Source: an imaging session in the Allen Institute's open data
# A motor cortex neuron that was most active before the task began

The neuron at the centre of this session could earn water for a mouse by becoming active. Over 24 minutes its output grew about fivefold, and the mouse went from winning half its trials to winning nine in ten. That looks like a quiet cell being trained to fire. Yet just before the first trial, with nothing at stake, the same cell had been above its working threshold 71% of the time. When the task began, that fell to 11%. All the improvement that followed brought it back only to 36%.

The improvement looks like the recovery of activity the circuit already had. In later trials the neuron began bursts about as readily as at rest, but licking cut its signal short. Much of the change was in timing: the neuron and several neighbours came back sooner after each drink, until the neuron was sometimes bursting before the next trial had started.

## The circuit and the task

The cells lie 180 µm deep in primary motor cortex, in layer 2/3, of a ten-month-old male mouse. Excitatory neurons in this layer combine input from sensory cortex and thalamus, excite one another, and drive the deeper layers that send commands out of cortex. Here they carried the slow calcium indicator GCaMP6s. Twenty-eight cells chosen by the experimenter were followed by two-photon imaging at about 19 frames per second. Activity is given as ΔF/F, the rise in brightness over baseline, so that 1 means a doubling.

One cell, the conditioned neuron, controlled a motorised water spout. After a sound cue, the spout stepped towards the mouth whenever the cell's brightness exceeded a threshold, and stepped faster the brighter it became. The steps followed the cell by about a quarter of a second. If the spout covered 6 mm within ten seconds, a lick released water. The cell then had to drop below threshold before the spout withdrew and the next cue sounded, usually 3.5 s after the reward.

Mice are known to learn this task within tens of trials, with the conditioned neuron changing more than most of its neighbours (Daie and colleagues, 2026, preprint). This session began with nearly three minutes of rest and went on to 172 completed trials, of which 145 were rewarded. After the first 64 trials, the experimenter cut the gain between cell and spout four times, ending at 47% of the starting value. Each cut meant that the same activity moved the spout less far.

All measurements below come from one day in one mouse, whose earlier training is unknown. No pupil or body measurements were available, so statements about arousal are guesses.

## 1. The conditioned neuron fell quiet when the task started

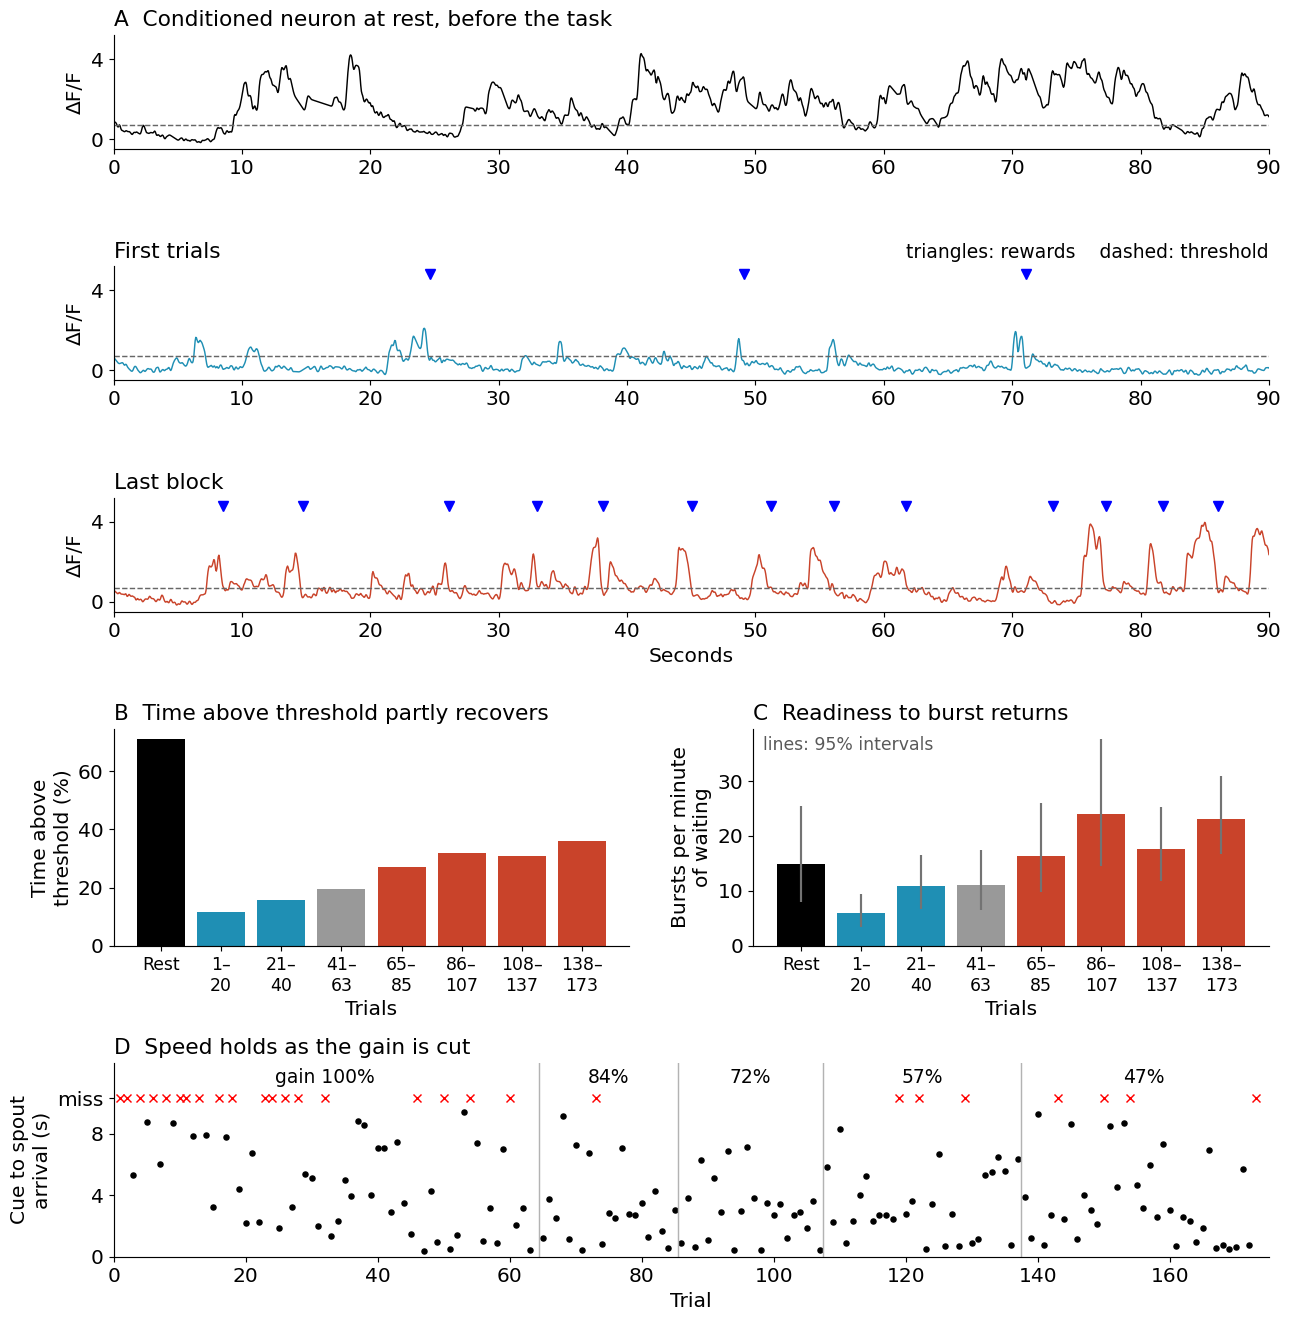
At rest, the conditioned neuron produced long episodes of activity that stayed above threshold for a median of 7.5 s. In the first block of trials its bursts lasted under a second. The cell was above threshold for 79% of the last 20 s of rest, and for 9% of the first trial, less than half a minute later.

Left undisturbed, the resting activity would have solved the task easily. Played through a model of the spout fitted to the real trials, it wins 94% of attempts in a median of 1.1 s, even at the lowest gain.

The busiest cells dimmed together. Between rest and the first 20 trials, the conditioned neuron lost 51% of its mean brightness, and the four other cells most active at rest lost 16 to 43%. The median neighbour lost only 3%, but most had little activity to lose. Losses of 42% and 43% belonged to two cells that I will call its partners. At rest the partners rose and fell together (correlation 0.7), and only weakly with the conditioned neuron (0.19 and 0.33). The name implies no synapse.

Brain movement probably shortens the bursts seen in the task (finding 5), but is unlikely to explain the whole drop. At moments when the tissue was within 0.7 µm of its usual position, the conditioned neuron was above threshold 72% of the time at rest and 17% in the first block. Bursts also started less readily. Per minute of waiting, meaning time spent neither bursting nor drinking, the cell began 15 at rest and 6 in the first 20 trials. Selection may contribute, because experimenters favour active cells and three minutes is a short sample.

The likely explanation is a change of state. In whisker motor cortex, many layer 2/3 neurons are known to be inhibited when the animal starts to move (Sreenivasan and colleagues, 2016). My guess is that these cells prefer quiet waiting, and that the alertness and fidgeting of the task suppressed them.

## 2. Its output then grew enough to absorb a halving of the gain

The conditioned neuron brought the spout home on 10 of the first 20 trials, taking a median of 6.9 s when it succeeded. In trials 41 to 63 it succeeded on 19 of 23, in 2.9 s. Through the four gain cuts it succeeded on 101 of 109, and the median time in each block stayed between 2.7 and 2.9 s.

Its output, meaning average brightness in excess of threshold while a trial was open, grew fivefold from the first 20 trials to the last block (95% interval 2.8 to 9.9). It doubled after trials 41 to 63 alone, yet ended at only 28% of its resting value. The shortfall lay in the length and size of bursts. From trial 65 on, the cell began about 20 per minute of waiting, no fewer than at rest, although the resting rate comes from only 13 bursts. Its floor also crept up by about 13%, which could be steady firing or a local optical change. Discounting that rise, its output still grew three- to fourfold.

Its output peaked around trials 86 to 107 and went no higher through the last two cuts. By then its activity was probably sufficient: replayed at the final gain it wins 21 of those 22 trials, though more slowly. With no block at constant gain for comparison, the session cannot separate a response to the cuts from continued practice.

Most neighbours did not share the rise. Between the first 20 trials and the last two blocks, the conditioned neuron's mean brightness rose 33%, while 21 of the other 27 cells, many of them nearly silent, stayed within 10%. Five rose and one lost a third. The partners did share it. Counting only open trials, which leaves out the growing time spent drinking, they brightened by 19% and 32%, against 32% for the conditioned neuron.

Reward may have favoured an input or a posture that engages this small group. But these are also the three cells that fell furthest when the task began, so the mouse may simply have been settling down.

## 3. Drinking quietens most of the strongly modulated cells

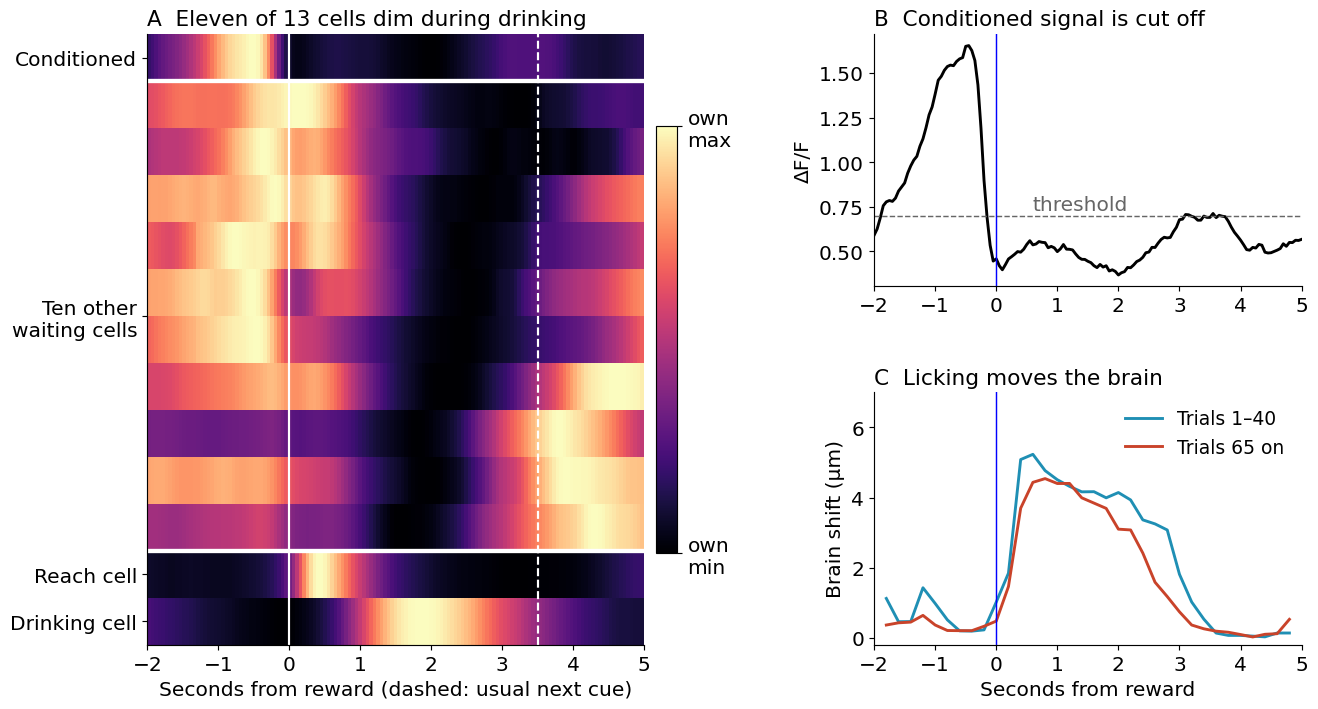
Thirteen of the 28 cells changed strongly around reward, by about 0.4 ΔF/F or more on average, and beyond what randomly shifted reward times produced (p < 0.01). The other fifteen changed by about 0.3 or less. Ten of those peaked together just after the first lick, a pattern that background glow or movement could produce.

Eleven of the thirteen, including the conditioned neuron and its partners, are waiting cells. They are active between drinks and sink to a minimum 1.5 to 3.3 s after reward. Only two cells do the opposite. One peaks 0.4 s after the first lick, and the other at about 1.9 s. The conditioned neuron's own fall is abrupt and probably mechanical. Apart from brief steps at the first lick, the other ten fade over one to two seconds and recover at different times. That suggests a real loss of firing, although movement probably alters its apparent depth.

Four waiting cells come back strongly around the next cue and could be mistaken for cue-responsive cells. But they start rising before the sound. They gain 0.94 ΔF/F when the previous trial ended in a drink, and only 0.18 when it was a miss. One of them, the end-of-drinking cell, shows no rise at all after a miss. They seem to mark the return from drinking to waiting.

Each of the thirteen kept the shape of its response from the first third of rewards to the last (median correlation 0.92, lowest 0.80). The pattern of which cells were active together at rest also resembled the pattern during trials (correlation 0.44, where chance rarely exceeded 0.22). That resemblance lay among the waiting cells, whose opposition to the other two appeared only in the task.

A plausible mechanism is competition, in which cells engaged by licking recruit inhibitory neurons that hold the waiting cells down. Withdrawal of an outside excitatory input would look the same, and no inhibitory cells were recorded.

## 4. The conditioned neuron came to burst before the cue

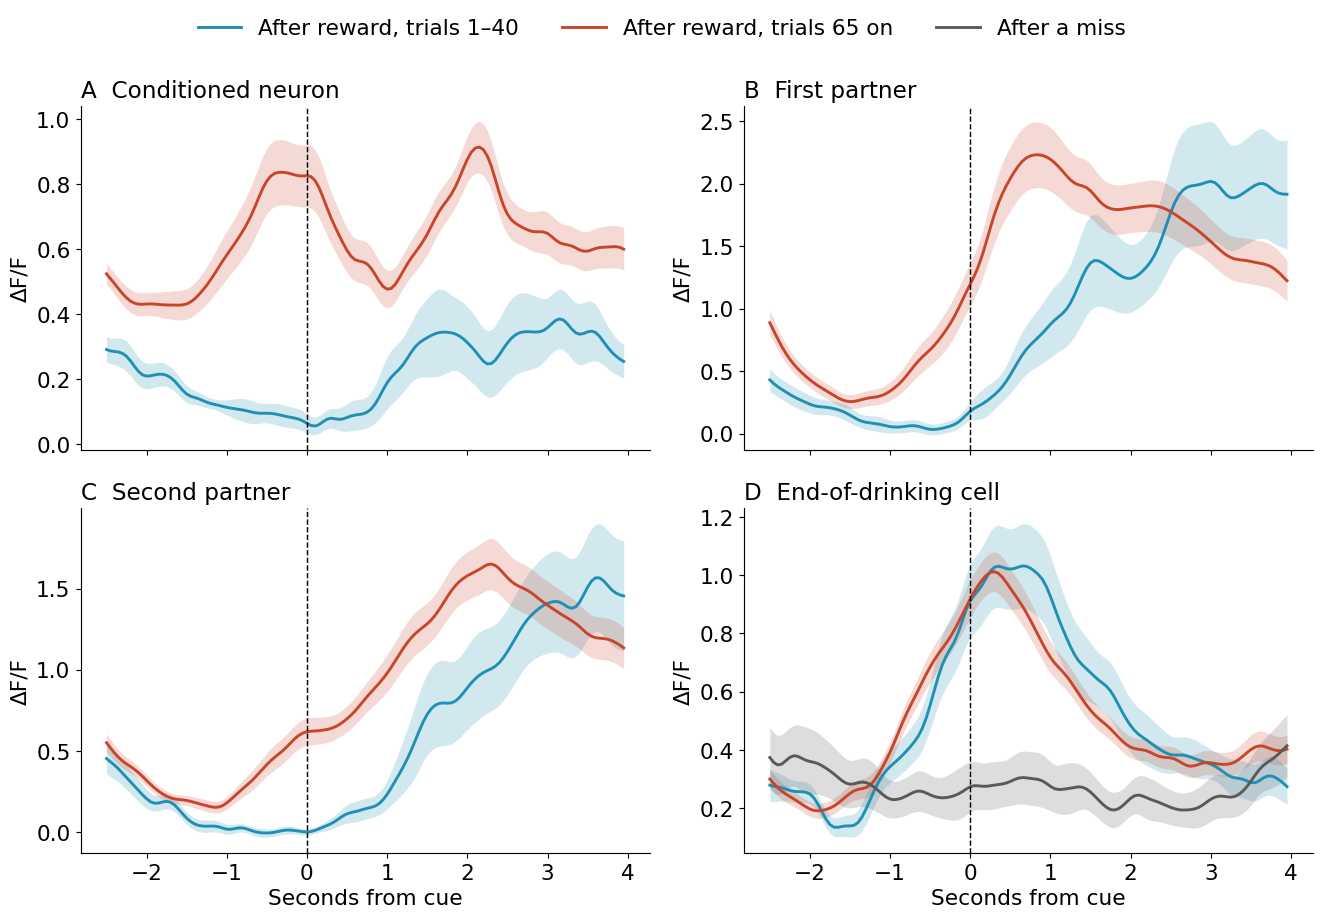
In the first 40 trials, the conditioned neuron took a median of 10 s to burst again after a reward. It never did so before the next cue, in 24 opportunities. From trial 65 onward the delay was 4.9 s, and the burst came before the cue in 32 of 98 opportunities (p < 0.001).

Activity before the cue cannot move the spout, but a burst still under way when the trial opens can. When the cell was above threshold for most of the preceding second, the spout arrived in a median of 0.9 s. Otherwise it took 3.7 s. The cue itself did not promptly trigger the cell. Bursts became more frequent only after about a second, which gives the average response its second hump.

The partners moved forward too, although their activity earned nothing. They regained a given brightness about 1.4 s and 1.1 s earlier than at the start, give or take a second. Most other waiting cells also came back sooner, and the median advance among all ten was about 0.8 s. The end-of-drinking cell hardly shifted (0.2 s).

Daie and colleagues found little change in conditioned neurons before trial start, but examined only the first 40 trials and a slightly earlier window. This cell also showed nothing in those trials. They did find that connections changed most among neurons active before trials, and proposed that learning routes this preparatory activity towards the conditioned neuron. The earlier restart here is compatible with that idea.

It need not be anticipation, however. The mouse may have finished drinking sooner, because the brain settled back from its licking position about half a second earlier in later trials. That could explain roughly half of the neighbours' advance. The bursts before the cue appeared a median of 2.6 s after reward, just as the brain settled, so some may have begun unseen during licking. The safest reading is that the waiting cells came to escape the after-effects of drinking faster.

## 5. Licking cuts off the signal that earned the water

The conditioned neuron appears to switch off with great precision as the spout arrives (panel B of the second figure). Its large bursts collapse in about 0.2 s, just before the tongue makes contact, and the signal is below threshold on 82% of rewards. Three quarters of its large bursts in the task ended abruptly, against a quarter at rest, when large peaks took about 1.5 s to lose half their height.

This is very unlikely to be inhibition alone, because the indicator keeps glowing after firing stops. The cause is probably mechanical. Licking displaced the brain by about 4.4 µm for two to three seconds. At the instant of collapse some other cells abruptly dimmed and others brightened, as expected when tissue moves under the microscope. A slow sideways drift of similar size did not dim the conditioned neuron, so speed or a change of focus probably matters. Fifty collapses without lick contact carried the same pattern (correlation 0.76), and may have been licks that missed.

The onsets of bursts look more like real activity. They came while the brain was near its usual position, and the accompanying changes in other cells were half as large. Those changes did partly mirror the movement pattern (correlation about −0.6), so some onsets may be the cell coming back into view.

The cell's true firing during drinking is therefore hidden, and its bursts in the task are probably longer than they look. The spout obeyed measured brightness, so reaching too early could stall it. Holding still may have been part of what was rewarded.

## 6. Two licking cells respond more when the spout stops farther away

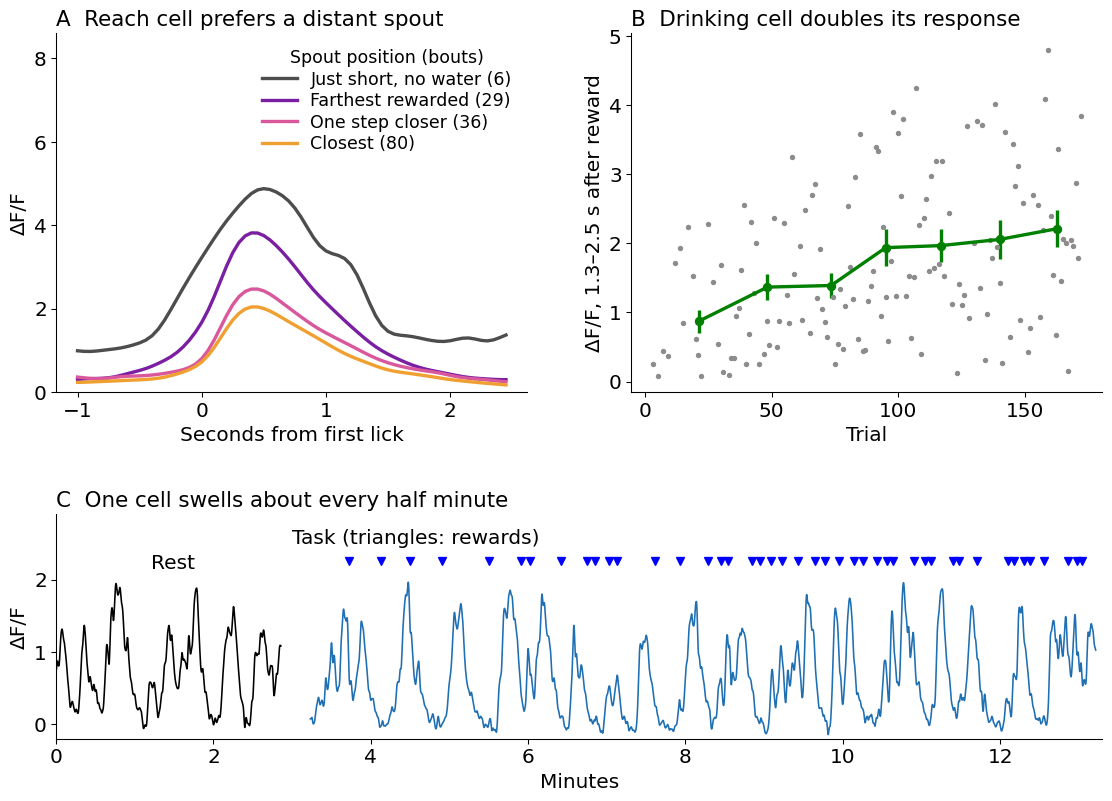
The cell that peaks just after the first lick looks like a reward detector, but it does not need water. Judging by its step count, the spout stopped at slightly different places on different trials, across at most a millimetre. The cell averaged 1.8 and 2.1 ΔF/F at the two nearest positions, which were almost the same place, and 3.3 at the farthest position that still paid. When the mouse touched a spout that had stopped one step short and got nothing, it reached 4.5 (six bouts in four trials).

Distance was partly the mouse's doing, since on far trials the conditioned signal collapsed about 0.3 s earlier, stalling the spout. The dependence on distance survived allowance for this, trial number, lick count and the size of the brain's shift, though it was clear only in the second half of the session. The cell's signal also fades while the brain is still displaced, which argues against a simple movement artefact. I call it the reach cell because it may reflect the effort of extending the tongue, or of correcting licks that miss. Distant spouts did receive fewer contacts, 11 against 14 in two seconds. Neurons in tongue and jaw motor cortex are known to encode lick direction (Mayrhofer and colleagues, 2019), so sensitivity to reach is plausible, but the tongue was not measured here.

The later-peaking drinking cell also preferred the far spout, responding with 2.5 ΔF/F against 1.4 for the closest. Its response more than doubled, from 0.95 in the first 40 trials to 2.2 in the last block, while its baseline held steady and licking stayed at 13 to 14 contacts in two seconds. This is the one cell whose mean brightness rose more than the conditioned neuron's, yet it is quiet just before the spout arrives.

Motor cortex pyramidal neurons reportedly habituate to reward over days (Lee and colleagues, 2022). This cell's growth within minutes might reflect falling thirst, a change in swallowing, or strengthening of inputs that are active at every reward. Whatever the cause, a large rise over a session does not by itself show that a cell is being trained.

## 7. One cell follows a half-minute rhythm of its own

One waiting cell swelled and faded far more slowly than the trial cycle, more than doubling in brightness at its peaks (panel C of the last figure). The swells came a median of 27 s apart during the task, with half of the intervals between 22 and 36 s. They were already present at rest, about 25 s apart, and continued as rewards became more frequent.

The rhythm is loose, closer to a recovery period than to a clock. High activity predicted low activity 15 s later, with a correlation of −0.36, and this held in every block. No other cell went below −0.12 at comparable delays. Rewards and brain position together explained only 16% of the cell's variation, and the rhythm remained when they were allowed for.

Cortical firing is known to fluctuate over tens of seconds, partly with arousal (Okun and colleagues, 2019). This cell may be an unusually clean reporter of such a cycle, or it may have slow adaptation of its own. One partner shared some of its slow fluctuation (correlation 0.46), which favours a common input. The conditioned neuron shared none (−0.05).

## What the session suggests

Among these hand-picked cells, the main division is between waiting and drinking, and it held throughout the task. Within it, the conditioned neuron regained its readiness to burst and returned earlier after each drink, which was enough to keep the water coming at half the gain.

The session cannot say whether synapses in motor cortex changed or the mouse settled in a way that releases the cell. It does show that the choice of baseline matters. Compared with the first trials, this neuron became much more active. Compared with rest, it ended up starting bursts about as readily, but they stayed much shorter.

